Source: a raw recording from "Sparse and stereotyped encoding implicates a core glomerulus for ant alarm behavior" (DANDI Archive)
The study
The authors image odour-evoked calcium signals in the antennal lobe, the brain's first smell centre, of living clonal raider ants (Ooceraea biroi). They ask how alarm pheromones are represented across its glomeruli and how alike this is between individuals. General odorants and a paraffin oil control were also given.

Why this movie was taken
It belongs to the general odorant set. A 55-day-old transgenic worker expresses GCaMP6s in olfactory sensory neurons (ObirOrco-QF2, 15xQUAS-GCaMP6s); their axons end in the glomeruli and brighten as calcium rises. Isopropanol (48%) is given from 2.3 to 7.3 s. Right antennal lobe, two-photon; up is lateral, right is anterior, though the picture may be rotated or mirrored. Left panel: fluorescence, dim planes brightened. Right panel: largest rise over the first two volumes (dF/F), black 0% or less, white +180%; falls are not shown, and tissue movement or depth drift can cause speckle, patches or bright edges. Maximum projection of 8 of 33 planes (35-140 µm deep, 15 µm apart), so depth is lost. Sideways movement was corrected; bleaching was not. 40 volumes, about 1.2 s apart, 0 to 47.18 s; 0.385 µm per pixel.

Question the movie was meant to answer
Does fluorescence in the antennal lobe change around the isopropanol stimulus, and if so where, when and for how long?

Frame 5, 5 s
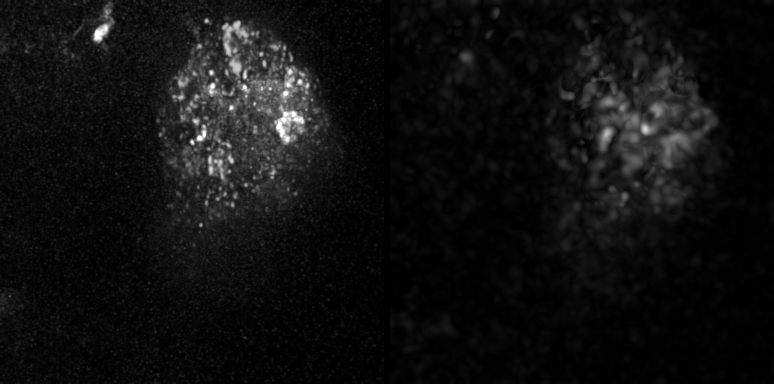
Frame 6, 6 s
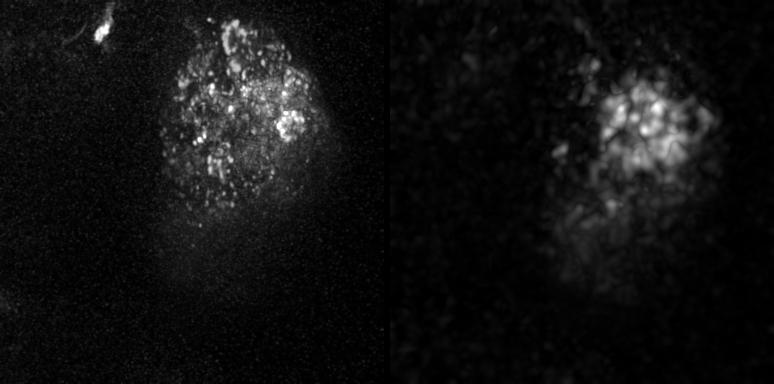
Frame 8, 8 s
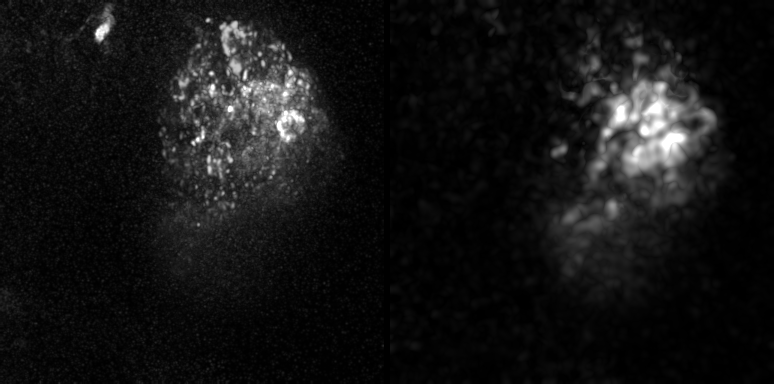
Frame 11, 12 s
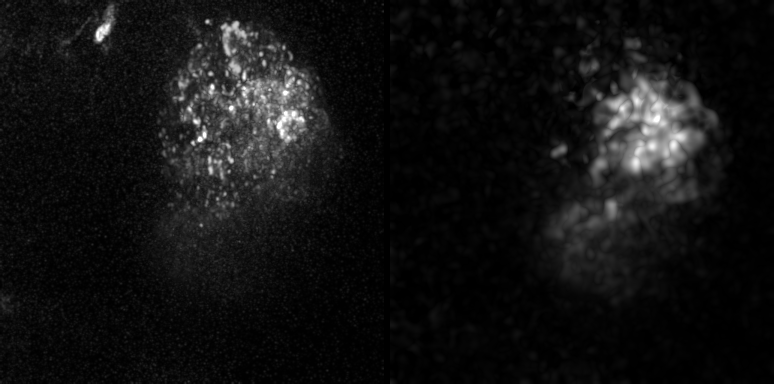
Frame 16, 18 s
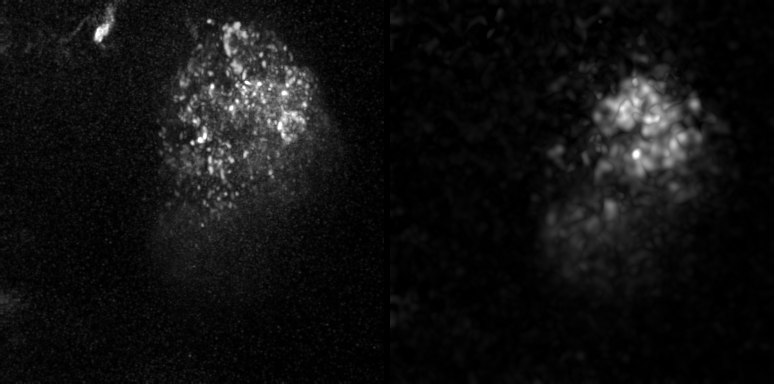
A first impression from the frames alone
One probable glomerulus dims during the odour while its close neighbour brightens. Seen: the fluorescence of the posterior clump falls by about a fifth by 6 s, is still low at 8.5 s, is near nine-tenths of rest at 12 s and is back near rest by about 18 s. A compact spot a short distance away rises over the same volumes and stays bar-shaped until about 17 s. Known: odours can silence some insect sensory neurons, and GCaMP can fall if resting calcium is held up by spontaneous firing. Inference: opposite signs in neighbours are harder to get from a uniform light or bleaching change, so inhibited input to one glomerulus is plausible. The earlier notes say the same region also dimmed in the repeat trial and with 3-hexanone, which points either to broadly tuned suppression or to a stimulus-locked movement. The dF/F map hides falls, so such responses could be missed across the whole dataset.

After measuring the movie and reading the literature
One ant smell-centre spot dims after odour
In one ant, a small cluster of scent-neuron endings lost about a quarter of its glow after an odour in three of three trials, while a spot beside it brightened in the main trial; this may be reduced nerve activity, but movement in depth and the odour-free air switch could not be tested.

The tests that would settle this could not be run: no raw planes, paraffin trials or second label were available. What follows is strong on the dimming and weaker on its cause.

Isopropanol excited much of this ant's antennal lobe. A signed map, which the supplied panel cannot show, also reveals compact areas that lose light. The clearest is the first reader's clump. Steady for five volumes, it fell by 23% at volume six, reached -28%, and was back at rest by about 18 s, while the small spot beside it rose by 150-200%. In fifteen late, odour-free windows the clump itself never fell by more than 6%. It dimmed in three of three trials of this one ant, two with isopropanol and one with 3-hexanone, and clearly in none of three other ants.

Did calcium fall, or did tissue move? Within the main movie, shift and dimming separate. At volume three the texture shifts but the clump barely changes; at volume six the texture is back and the clump has lost a fifth of its light. Correction with three texture indices leaves the dip. Bleaching cannot recover.

Several measurements go the other way. Searching unexcited tissue for the largest fall without odour finds -20% or lower in 4 of 15 windows and -25% at worst, so the size alone is not exceptional. In the repeat trial a movement accompanies the odour, the clump is slightly brighter at volume six and falls only later. With 3-hexanone the pattern itself changes, and the pose test is uninformative. The punctum comparison is underpowered and the surround also fell. A brighter neighbour sinks without clear recovery, perhaps partly drift, and another patch starts with the movement at volume three. The eight projected planes are 15 um apart, so a gain between planes would be invisible: projection could make a depth slip look like a loss.

I put a true fall in sensory-axon calcium at about 55% and a local depth or air-pulse movement at about 35%. The mechanism of any inhibition is untested.

The kind of response is known. Decreases made up 12% of glomerular responses in Camponotus projection neurons. The nearest paper I opened, from the same laboratory, reports a very small negative deflection to propionic acid in the same sensory axons, while counting only rises as responses. Inhibition between neurons sharing a sensillum and GABA at terminals are known in flies. The source paper could not be read. What would remain new is a fall of about a quarter, to these odours, amid broad excitation, in one ant.

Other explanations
1) Local movement in depth or an air-pulse effect, about 35%. For: planes are 15 um apart and a disc is about 10 um wide, so a glomerulus can slip between them unseen; falls of 20-25% occur elsewhere with no odour; movement at the stimulus in the repeat (B match 0.22-0.38 at frames 6-7) and growing pattern change with 3-hexanone. Against: B returns to its resting pattern at frame 6 while dim; top, posterior and soma windows stay at 0.80-0.94 in frames 6-12 of the main movie. A local slip that leaves texture unchanged is not excluded. 2) Bleaching, laser or slow drift, about 3% for B because B recovers; likely contributes to C and the late fall of the anterior bright cluster. 3) Display or projection artefact alone, about 3%: fixed contrast, unique frames; brightness from another plane should dilute a fall, but projection does hide a compensating gain between planes. 4) Indicator pH or solvent effect, about 4%: should not be confined to one clump.

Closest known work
Nearest: PMC11265976 (opened). Same species, line, neurons and odours; a 'very small negative deflection' to propionic acid in glomeruli G2 and G3 of young ants. Left as new, if real: a larger fall (about a quarter), another place, and isopropanol or 3-hexanone, which it describes as broadly exciting. PMC2841603 (opened): Camponotus fellah, 12% of glomerular calcium responses were decreases, on the same map as rises, including to alcohols; recorded in projection neurons, not sensory axons. PMC6451019 (opened): fly neurons sharing a sensillum inhibit each other electrically; mechanism only. PMC4994068 (opened): presynaptic GABA receptors shape fly sensory terminals. PMC6957311 (opened): fly odour-evoked inhibition maps by chloride sensor. PMC9940637 (opened): ant basiconic sensory neurons fire spontaneously and are coupled. PMC2830253 (abstract only): odorants raise or lower basal firing.

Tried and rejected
Residual sideways drift in the posterior window: at most about 0.3 px in the main movie, but up to 1 px with 3-hexanone. Puncta test: all puncta in B and C fall, but B has only 3 (B v surround p = 0.10; C p = 0.018) and the surround also fell, by a median 12% and 7%. Whole-lobe false-positive search, all discs: late windows reach -20% in 6 of 15 (main), 3 of 15 (repeat) and 15 of 15 (3-hexanone), but these include excitation decaying, so I repeated it on unexcited discs: 4, 2 and 0 of 15. The disc rank of 0.05% uses overlapping discs and is not a p value. Pose regression for the repeat: I first took residuals of -12% as most of the effect removed; they are measured against low late frames, and the pre-odour residual is +14 to +22%, so that regression neither removes nor proves the fall. C in 3-hexanone rises to +35% after an early fall. Ant B's similar-looking pair: an adjacent spot rises to +91%, but C-like noise includes +24% at frame 3. Plane-by-plane analysis impossible.

